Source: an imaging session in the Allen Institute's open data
# One picture shifts inhibitory activity towards the surface of mouse visual cortex

A mouse watched eight natural pictures for an hour, each flashed over and over. One picture drove the inhibitory neurons of its primary visual cortex more weakly than any other, judged by the response to each flash. Yet in the top tenth of a millimetre of cortex, the same picture raised inhibitory activity to its highest level, about twice the average for the others. At the same time a second, mostly deeper set of inhibitory cells lost most of their response. The split came with practically every appearance of the picture, both while the mouse was working for water and after it had given up.

In this patch of cortex, then, what is on the screen helps decide which inhibitory cells are active, and at what depth. Two broader signals ride on top of that choice: most cells respond more to a new picture, and most quieten when the mouse stops running.

## The circuit and the experiment

Cortical inhibitory neurons, or interneurons, come in families with different targets. Parvalbumin cells inhibit the cell bodies of excitatory neurons. Somatostatin cells inhibit their dendrites, and also inhibit other interneurons. VIP cells, concentrated in the upper layers, mainly inhibit somatostatin cells. Layer 1, at the surface, has its own interneurons, many marked by the gene NDNF, which inhibit the topmost dendrites. In this mouse the calcium indicator jGCaMP8s was targeted to all the families together. Any family name attached to a cell below is therefore a guess.

The Allen Institute imaged eight planes, nominally 24 to 300 µm deep, in one column 400 µm wide, about 9.5 times a second. This account rests on 469 cell bodies. "Upper" means the 178 at 24–106 µm, roughly layer 1 and the top of layer 2. "Deep" means the 175 at 222–300 µm, roughly lower layer 2/3. Activity is given as percentage change in fluorescence (ΔF/F), where zero is a cell's baseline and need not mean silence. Cells at the edge of the field are left out, because many slid in or out of view.

The mouse, a four-month-old female, was at the first training stage that uses natural pictures. A picture appeared for 0.25 s every 0.75 s, with grey in between. After a run of typically 14 flashes it changed, and a prompt lick earned water. There were 266 changes, 17 of which came with free water. The mouse ran on a disc for 85% of the hour.

## One picture splits the interneurons by depth

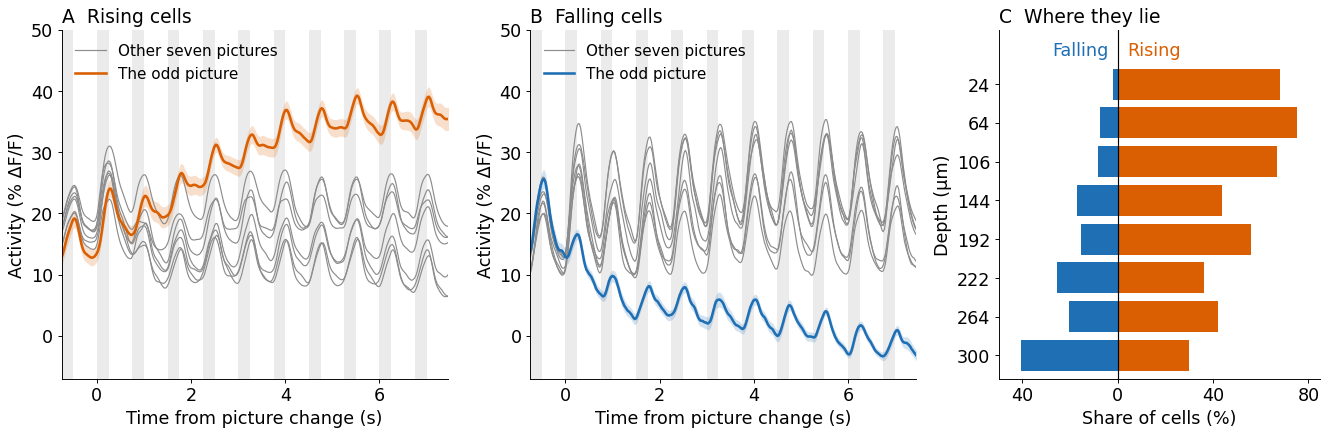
*A, B: activity after a picture change, with cells chosen on one half of the runs and plotted on the other. Grey bars mark flashes. C: share of each group at each depth.*

Nearly every interneuron (98%) held a level of activity that depended on the picture, even in the grey gaps. Every picture shifted many cells, and one lowered about half of them. The most extreme was number 62 of the Allen set, called the odd picture here. Its repeated flashes raised the average cell by only 3.9% ΔF/F each, against 6.7% for the other seven.

Over several flashes, however, 245 cells climbed above their level for the other pictures, and 81 sank below it. With picture labels shuffled, at most 12 cells did either. These rising and falling cells are the two sides of a continuous spread, not proven types. After about five seconds the rising cells stood at 36% ΔF/F, against 16% for other pictures. The falling cells stood at zero, against 22%. The gap between the groups was wider in all 34 runs of the odd picture than in 95% of other runs.

The two groups formed opposite gradients. Among upper cells, 70% rose and 6% fell. Among deep cells, 36% rose and 29% fell, and at 300 µm the falling cells were the larger group. The upper average therefore went from 15% to 29% ΔF/F, while the deep average stayed near 15%. Upper cells also agreed closely about all eight pictures. A single shared pattern of preference accounted for 62% of the variation in their tuning, against just over a third in deep cells.

Running does not explain the split. The mouse averaged 33 cm/s during the odd picture and 31 cm/s during the others, and the split appeared at both low and high speeds. Nor does stray light from the surrounding mesh of axons and dendrites, the neuropil. The neuropil around falling cells brightened while they dimmed, and 96% of rising cells still rose with all of it subtracted. The depth gradient also held among cells whose focus stayed steady. A change in pupil or gaze brought on by this picture remains possible.

Other work suggests a mechanism. In visual cortex, somatostatin cells prefer high contrast, whereas VIP cells prefer low contrast, and the two inhibit each other (Millman et al., 2020, eLife). In auditory cortex, somatostatin cells also strongly inhibit layer 1 NDNF cells (Abs et al., 2018, Neuron). My guess is that the odd picture offers little contrast to this part of the visual field. It then fails to recruit somatostatin cells, and VIP and layer 1 cells escape their inhibition. The pictures themselves were not available to check this.

Two brief periods without pictures give partial support. After the last flash of the session, 90% of falling cells dropped and 80% of rising cells climbed, much as for the odd picture, although the mouse was sprinting at the time. Before the first flash, falling cells were again quiet, but so were most rising cells. Low activity in the falling cells is evidently not enough to lift the rising ones.

## Falling cells lose their flash response at once, but levels shift slowly

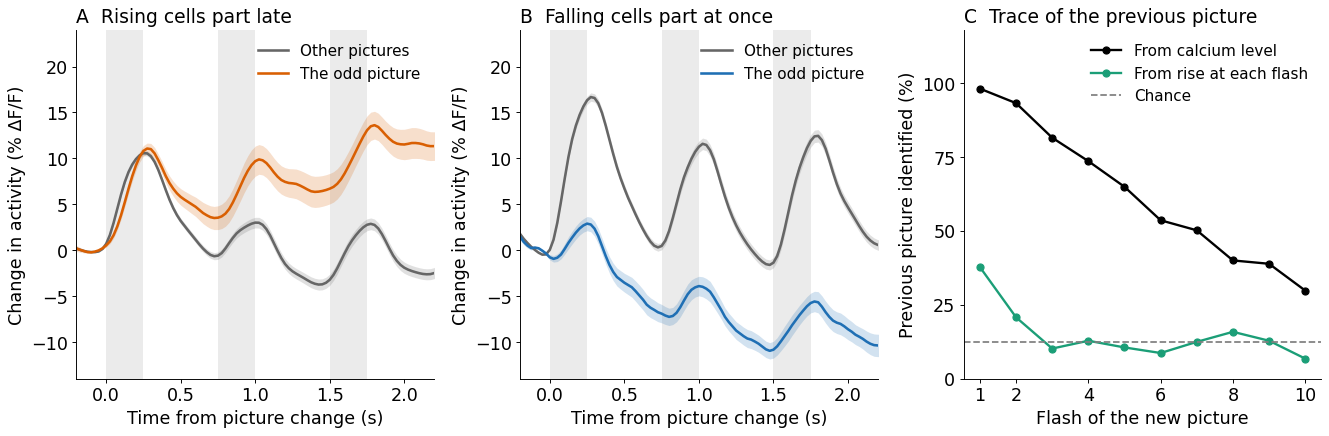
*A, B: the first three flashes after a change. C: how often the previous picture could be identified from the whole population, on held-out runs.*

Falling cells distinguished the odd picture within about 0.1 s. They answered its first flash with 2% ΔF/F, against 16% for a change to any other picture. Rising cells answered that first flash like any other, reaching about 9.5% either way, if slightly later. They drew level as the flash ended and were clearly ahead by half a second, or by a quarter of a second with all the neuropil subtracted. This order fits a release from inhibition, though it does not prove one.

The rising cells then climbed with a time constant of 2.5 s. When the picture was replaced, they came down with a time constant of 2.7 s. The level of the falling cells was just as sluggish. It sank for some six seconds and recovered with a time constant of 2.2 s, although their flash response returned in full with the first flash of the next picture.

Across all pictures, such slowness left a long trace of the past. The population's calcium levels identified the previous picture 65% of the time at the fifth flash of the new one, and 30% of the time at the tenth, nearly seven seconds on. Chance is about one in eight.

This looks like a memory, but lingering calcium is the simpler explanation. Equal rise and decay times are what a passive store would give. It would have to be a second, slow component of the signal, since each flash response halves within about 0.15 s of its peak. The fresh rise at each flash also forgot quickly: it identified the previous picture 38% of the time at the first flash, 21% at the second, and at chance from the third. Interneurons can build up their responses over seconds (Heintz et al., 2022, Nature Communications), and some of that may happen here. But these cells could equally be switching their firing within a flash or two, with calcium catching up afterwards.

## Rising cells fluctuate together, with little opposition from falling cells

Activity also varied from one run of a picture to the next, beyond what running, licking and slow drift could explain. Rising cells shared these fluctuations. Pairs in different planes had a mean correlation of 0.26, against 0.06 for pairs of falling cells. An upper rising cell matched a deep rising cell (0.23) far better than a deep rising cell matched a deep falling cell (0.03). Group membership thus mattered more than depth. The contrast survived full neuropil subtraction (0.17 against 0.05) and comparison of cells with similar signal quality.

If falling cells simply held the rising cells down, the two should also move in opposition from run to run. Any such see-saw was weak. The average pair had a correlation of 0.01. The two group means had a correlation of 0.11, which turned to about −0.2 with all the neuropil subtracted, so shared stray light could be hiding a modest opposition. Across the other seven pictures, a high level in one group did not predict a low level in the other.

The rising cells probably share a broadcast input, such as an arousal signal or feedback from other areas, which the falling cells follow less. A common drive could also mask inhibition between the groups. Alternatively, the groups may just receive different visual inputs and hardly interact. This session cannot decide between these accounts.

## Interneurons keep signalling change after the mouse stops reporting it

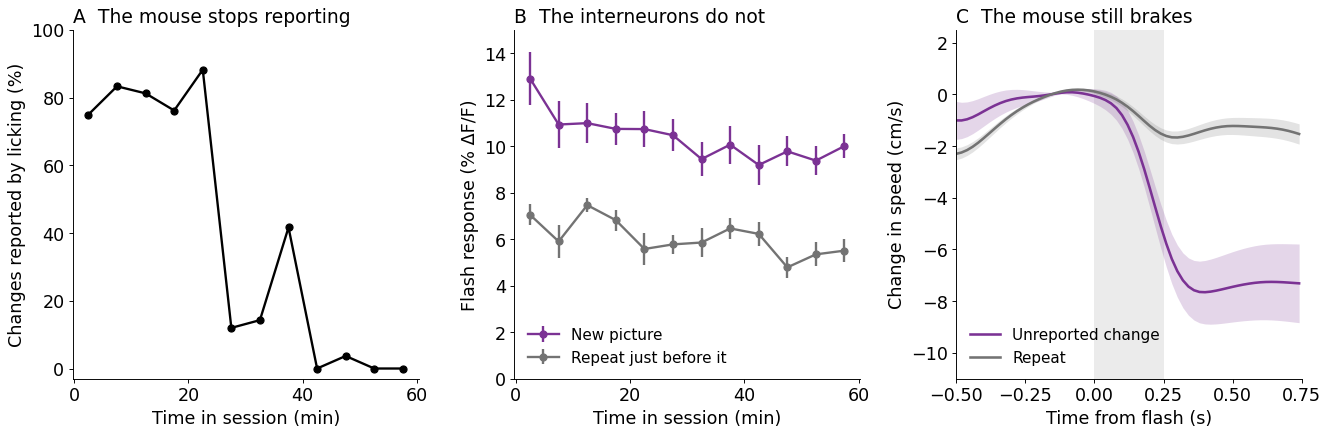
*A: reported changes in five-minute bins. B: mean response of all cells to changed and repeated flashes. C: running speed around flashes without licks, after minute 25.*

Flashes excited 95% of the interneurons and suppressed 3%. Subtracting all the neuropil, which probably overcorrects, makes this 75% and 14%. In mice long trained on this task, VIP cells are suppressed by familiar pictures and driven by novel ones (Garrett et al., 2020, eLife). The scarcity of suppressed cells here would fit pictures that are not yet thoroughly familiar, although the mixture of families makes the comparison loose.

A new picture evoked 1.7 times the response of the repeat just before it, 10.2% against 6.0% ΔF/F. The boost was reliable in 77% of cells, and no cell showed the reverse; with all the neuropil subtracted, it stayed reliable in just under half. It added about four points in both upper and deep cells, which was proportionally more in the upper ones (1.9 against 1.6 times), and it was gone by the second flash. Whether the previous change had been rewarded made no reliable difference. The likely source is adaptation: inputs tuned to the repeated picture weaken, and a new picture recruits fresh ones.

The mouse supplied a test of whether this signal depends on doing the task. For the first 25 minutes it reported 60 of 74 changes (81%), while licking at 18% of comparable repeats. Then it largely quit, reporting 17 of 175 (10%), and its mean speed rose from 19 to 31 cm/s.

The interneurons carried on. Their boost was 1.74 times on reported changes and 1.73 times on 150 late changes that drew no lick. A readout trained on the first 25 minutes told late, unreported changes from repeats 79% of the time, where chance is 50%. The response was not wholly indifferent to behaviour. In absolute size it was about 16% larger on reported changes, allowing for picture, speed and time in the session.

The mouse's legs showed that it still registered changes. Within half a second of an unreported change it slowed by 7.2 cm/s, against 1.5 cm/s after a repeat. Braking was not the source of the neural boost, which remained (9.6% against 6.1%) on 34 changes where speed barely altered. The late failures therefore probably reflect lost motivation, with the visual signal still reaching both cortex and movement.

## Stopping to drink lowers inhibitory activity at every depth

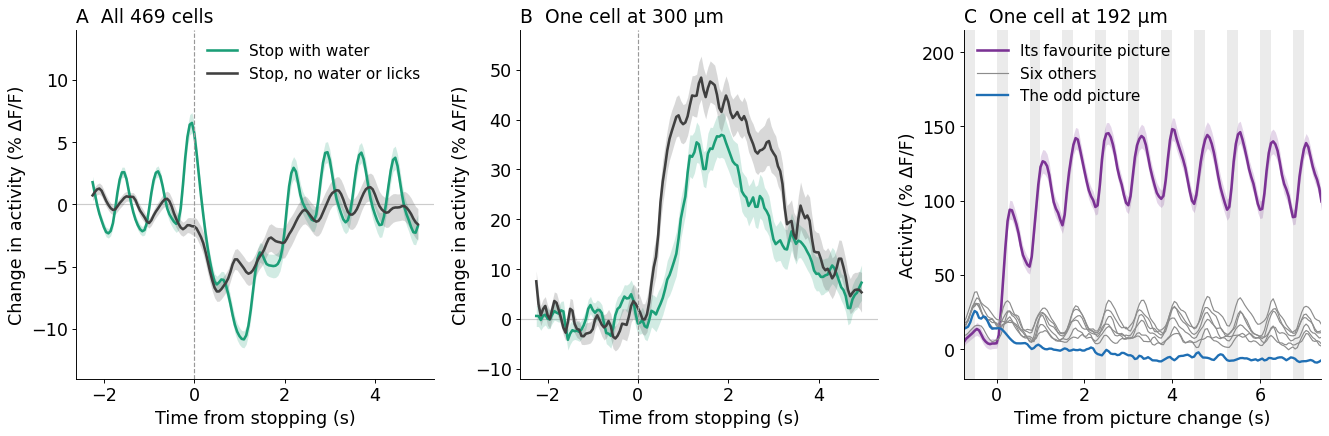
*A: mean activity around stops. Rewarded stops follow a picture change, so they keep the flash rhythm. B, C: two exceptional cells, described further below.*

Reward rapidly activates most VIP cells across the cortex in mice learning an auditory task (Szadai et al., 2022, eLife). No such burst stood out here. Around the time water arrived, only six cells were more active than after unrewarded changes. About a second into the 65 stops that came with water, 85% of cells were reliably less active, and the population had dropped by 8.5 points of ΔF/F. Activity recovered within about two seconds, as the mouse set off again, and a few dozen cells then overshot.

Most of the drop belongs to stopping. On 62 stops with neither water nor licks, 61% of cells fell, and the population lost 5.6 points. These dry stops came mostly late in the session. Rewarded stops after minute 25 gave 7.4 points, which was not reliably different, and the gap nearly closed when the mouse stayed fully still for a second. The flash response shrank too, from 7.0% at moderate running speeds to 4.1% when the mouse stood still.

Rising and falling cells both dropped, so stopping acts on the circuit quite differently from the odd picture. A shift of focus is an unlikely cause, because cells that brightened and cells that dimmed with the session's slow drift both lost activity at stops. Running is known to raise the activity of VIP, somatostatin and parvalbumin cells during visual stimulation (Pakan et al., 2016, eLife). Losing that drive probably causes the dip, and it could be hiding a smaller reward response.

## Picture preferences outlast the change in behaviour

Each cell's pattern of activity across the eight pictures changed little when the mouse quit. The median correlation between its pattern before and after minute 25 was 0.81, against 0.15 between different cells. Leaving out the odd picture barely lowered it (0.78). A readout of calcium levels trained on the early period named the current picture in 98% of later runs, once each cell's overall level and range were adjusted.

There was some real change. Random splits of the same runs gave a correlation of 0.89, and a cell kept its favourite picture across time in 57% of cases, against 69% across random splits. Preferences measured from the brief rise at each flash were noisier and showed a similar loss (0.59 against 0.73). Cells with steady focus changed as much as the rest, so drift of focus is an unlikely cause. The pattern suggests preferences set by fixed wiring, with modest adjustment by behavioural state or gaze.

## Two cells break the rules

One cell at 300 µm became active when the mouse stopped. It rose on 91% of 145 stops, gaining 33 points of ΔF/F with water and 43 points without, one to two seconds after the halt. Its raw fluorescence climbed while the neuropil around it dimmed. No other cell was as negatively related to running. Interneuron subtypes are known to differ in how they follow brain state (Bugeon et al., 2022, Nature), and this cell may belong to a type that favours stillness.

Another cell, at 192 µm, was nearly a detector for a single picture. It averaged 120% ΔF/F for that picture and no more than 22% for any other, and it fell below its baseline for the odd picture. It kept the same favourite early and late. Interneurons are usually thought to pool many differently tuned inputs, but this one seems to sample a narrow set. A stray labelled excitatory cell cannot be excluded.

## What this means for the circuit

This session shows three separable influences on one column's interneurons. The picture sets the balance between a coherent group, commonest near the surface, and a more individual, mostly deeper one. A change of picture briefly boosts both, whether or not the mouse reports it. Stopping lowers both.

If the guesses about cell families are right, a picture that drives the column weakly does not simply produce less inhibition. It exchanges somatostatin inhibition for the activity of VIP and layer 1 cells, which would alter how excitatory dendrites weigh their inputs. That remains a hypothesis from one column in one mouse, with no record here of excitatory cells, pupil or gaze. It makes a clear prediction: the falling cells should prove rich in somatostatin, and the upper rising cells rich in VIP or NDNF.

